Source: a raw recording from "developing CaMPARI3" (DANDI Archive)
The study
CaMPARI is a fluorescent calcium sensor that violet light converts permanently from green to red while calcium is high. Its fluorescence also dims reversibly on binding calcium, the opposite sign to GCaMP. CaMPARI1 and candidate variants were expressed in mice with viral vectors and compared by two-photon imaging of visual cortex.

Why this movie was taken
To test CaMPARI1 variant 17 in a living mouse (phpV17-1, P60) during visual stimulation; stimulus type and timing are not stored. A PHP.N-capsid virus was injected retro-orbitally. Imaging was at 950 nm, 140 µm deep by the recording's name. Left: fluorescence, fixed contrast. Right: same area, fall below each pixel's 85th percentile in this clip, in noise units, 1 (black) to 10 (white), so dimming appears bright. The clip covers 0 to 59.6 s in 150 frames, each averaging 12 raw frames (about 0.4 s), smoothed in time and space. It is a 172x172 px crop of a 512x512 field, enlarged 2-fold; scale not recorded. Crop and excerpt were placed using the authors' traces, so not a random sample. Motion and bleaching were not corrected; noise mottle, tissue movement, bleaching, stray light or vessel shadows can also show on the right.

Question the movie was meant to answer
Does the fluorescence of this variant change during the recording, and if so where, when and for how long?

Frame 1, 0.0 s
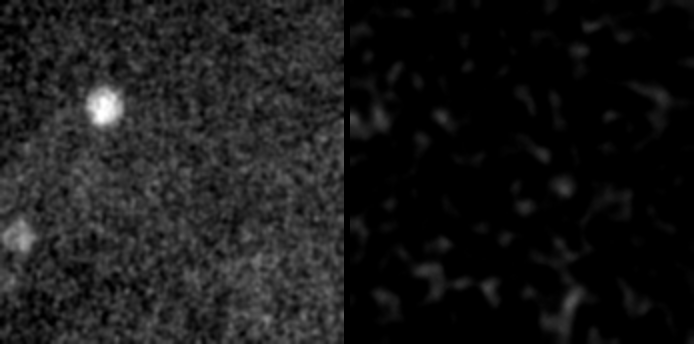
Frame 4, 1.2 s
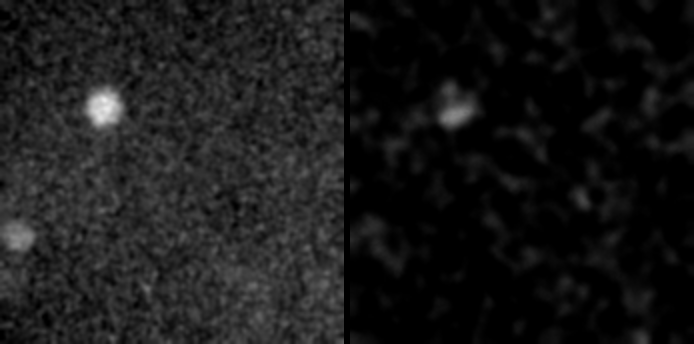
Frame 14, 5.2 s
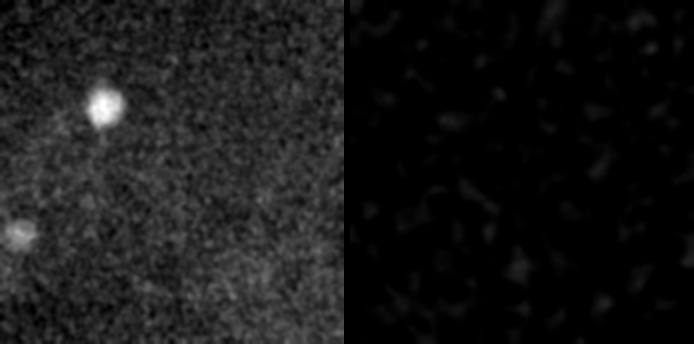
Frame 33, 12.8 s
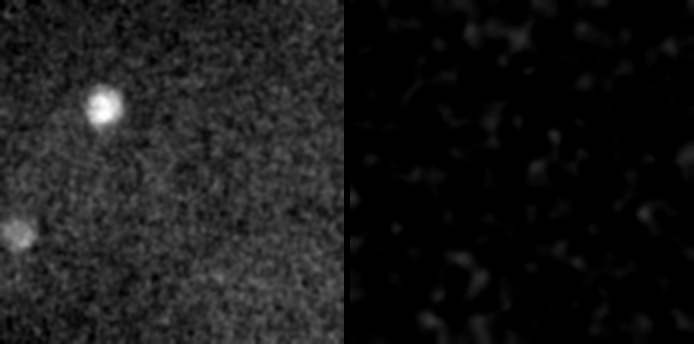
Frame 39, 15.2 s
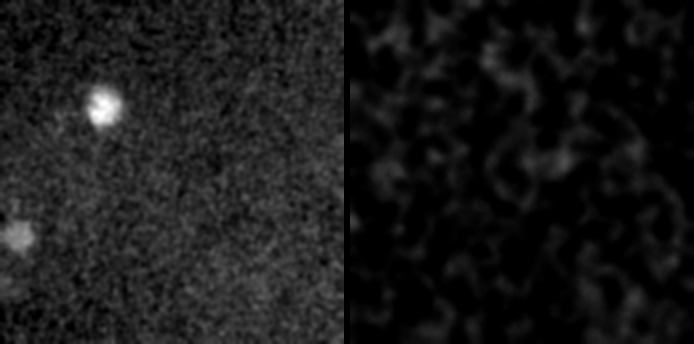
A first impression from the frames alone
Dimming episodes recur about every 8 s, suggesting a hidden stimulus clock. Seen: the soma's drops begin near 0.8, 16.0, 24.4, 31.6-32, 41-42, 48.4 and 56.8-57 s, with a fall of only a few per cent near 10 s. A grid of about 8 s starting near 0.5-0.8 s puts a step close to every one, mostly within 1 s. The quiet stretches (about 5-8, 12-16, 19-24, 35-40, 44-48, 54-56 s) fall in the later half of each cycle; the tail at 28.4-31.2 s is the exception. Established: mouse visual cortex is often tested with gratings alternating with blank screen for a few seconds each, and spiking should dim unconverted CaMPARI. Inference: the weak, individually doubtful dips may be responses to a regular stimulus whose timing was not stored. The grid was found after the fact from one cell, and some onsets (10 s, 32 s, 41-42 s) are weak or coincide with movement. Regular movement evoked by the stimulus would give the same rhythm.

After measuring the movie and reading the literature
An eight-second visual stimulus clock explains the dimming
A visual cortex neuron's calcium sensor dims on an 8-second cycle with the same timing, counted from the start of each recording, as the brightest cell in five other recordings, so the unrecorded stimulus was probably the ordinary 4 s blank and 4 s moving stripes.

What could not be shown comes first. There was no stimulus log and no recording without a stimulus, and this clip alone does not establish a period: one fitted on half of it fails on the other half, and its autocorrelation has no peak at 8 s.

The dips themselves are there. The bright soma darkens at about the listed times by roughly 7-25% relative to its surroundings, slightly underestimated because of display saturation. Eight seconds is the best single period but explains only 30% of the variance.

The decisive test uses raw frame numbers. A stimulus started with acquisition should align across recordings when time is counted from the first raw frame, not from the clip's start. In 6 of 6 recordings from five mice, the brightest cell's trough falls at 6.55-7.42 s of an 8 s cycle in raw time (p below 1e-4), and is scattered in clip time (p 0.69). The five clips that did not suggest the period agree among themselves (p 5e-5), and among periods from 5 to 14 s only 8.0 s aligns them. Their average cycle predicts this soma (r 0.46, p 0.005). Choosing excerpts around dips, averaging 12 frames or smoothing by 0.4 s cannot align phases in raw time.

Of 11 cells measured, 10 share the phase and one does not. Brightest cells fall in 37 of 42 second-half windows and 2 of 42 first-half ones, a contrast partly built in because the latter start near the trough. Two clips are weak alone.

Movement is the main remaining rival. Regressing it out lowers R2 from 0.30 to 0.19 here, halves it in other3 and abolishes it in the variant 9 movie, but leaves other2 unchanged and the shared phase intact (p 3e-4). Axial movement is untested. A laser-power cycle fits poorly: the two cells here have unrelated amplitudes (r -0.04), although pairs in other2 and other3 correlate (0.93, 0.83).

That the event is a grating is inferred. A recording of 9640 frames at 30 Hz lasts 321.3 s, forty 8 s cycles plus 1.3 s. PMC9871923, with a matching set-up, used 4 s gratings in eight directions, five repeats, with 4 or 8 s of gray, and reported CaMPARI dimming; 8 x 5 x 8 s is 320 s. The dandiset's own paper was not found.

So the hidden clock is probably an ordinary protocol. What remains new is practical: stimulus timing for these six files can probably be recovered from frame numbers. Direction tuning as the cause of uneven dips is not supported.

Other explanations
1. Chance rhythm found after the fact (about 2%). For: half-split and autocorrelation fail here. Against: five clips not used to suggest it agree in raw time. 2. Stimulus-evoked movement or focus change (about 5-8% as main cause here; likely contributes in other6 and other3). For: apparent x motion has 8 s R2 0.55 in other6 and 0.27 in other3; regression cuts the cell's R2 to 0.03 and from 0.56 to 0.30. Against: shifts under half a display pixel; other2 unchanged (0.70 to 0.72); main motion has R2 0.06 and 0.00; soma width, a rough focus proxy, does not follow the main soma (r 0.03). True axial motion unmeasured. 3. Laser-power or gain cycle (about 2%), which ring subtraction would not remove. For: window amplitudes of the two brightest cells correlate at 0.93 in other2 and 0.83 in other3. Against: -0.04 in main, 0.26 and 0.32 for the third cells, and one cell unlocked. 4. Monitor light leak or vessel shadow (under 5% for somata). For: the background also dips in the same half-cycle, though weakly in other5 (p 0.11). Against: uniform offset is removed by the ring; signal sits on cell bodies in five of six crops. 5. Anaesthesia or arousal rhythm (under 2%): would not share phase with recording start in five mice.

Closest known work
Nearest: PMC9871923 (opened): same sensor family, V1, 950 nm, 30 Hz; fluorescence decreases during 4 s gratings followed by 4 or 8 s gray, some direction-tuned. Differs: CaMPARI1 and CaMPARI2 by AAV injected into cortex, not variant 17 by systemic PHP.N. Left as new: only that the missing timing of these files can be read from frame numbers, and one more sensor variant behaving as expected. PMC6202339 (opened): CaMPARI2 responses to eight grating directions in V1. PMC10570384 (opened): 4 s grating plus 4 s gray with jGCaMP7s; 4+8 s for CaMPARI2 photoconversion. PMC5519560 (abstract only): neuropil modulated by gratings in mouse V1, OGB and GCaMP6s.

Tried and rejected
Half-split and autocorrelation inside this clip (failed). Clip-time alignment as a control (absent, p 0.69). Sham periods 5-14 s (only 8.0 s aligns). Motion regression (weakens here, removes the effect in other6). Global gain from between-cell amplitudes (does not fit). Direction tuning (unsupported). Could not be run: full raw recording, all cells of the 512x512 field, axial motion, stimulus-free control, stimulus log.

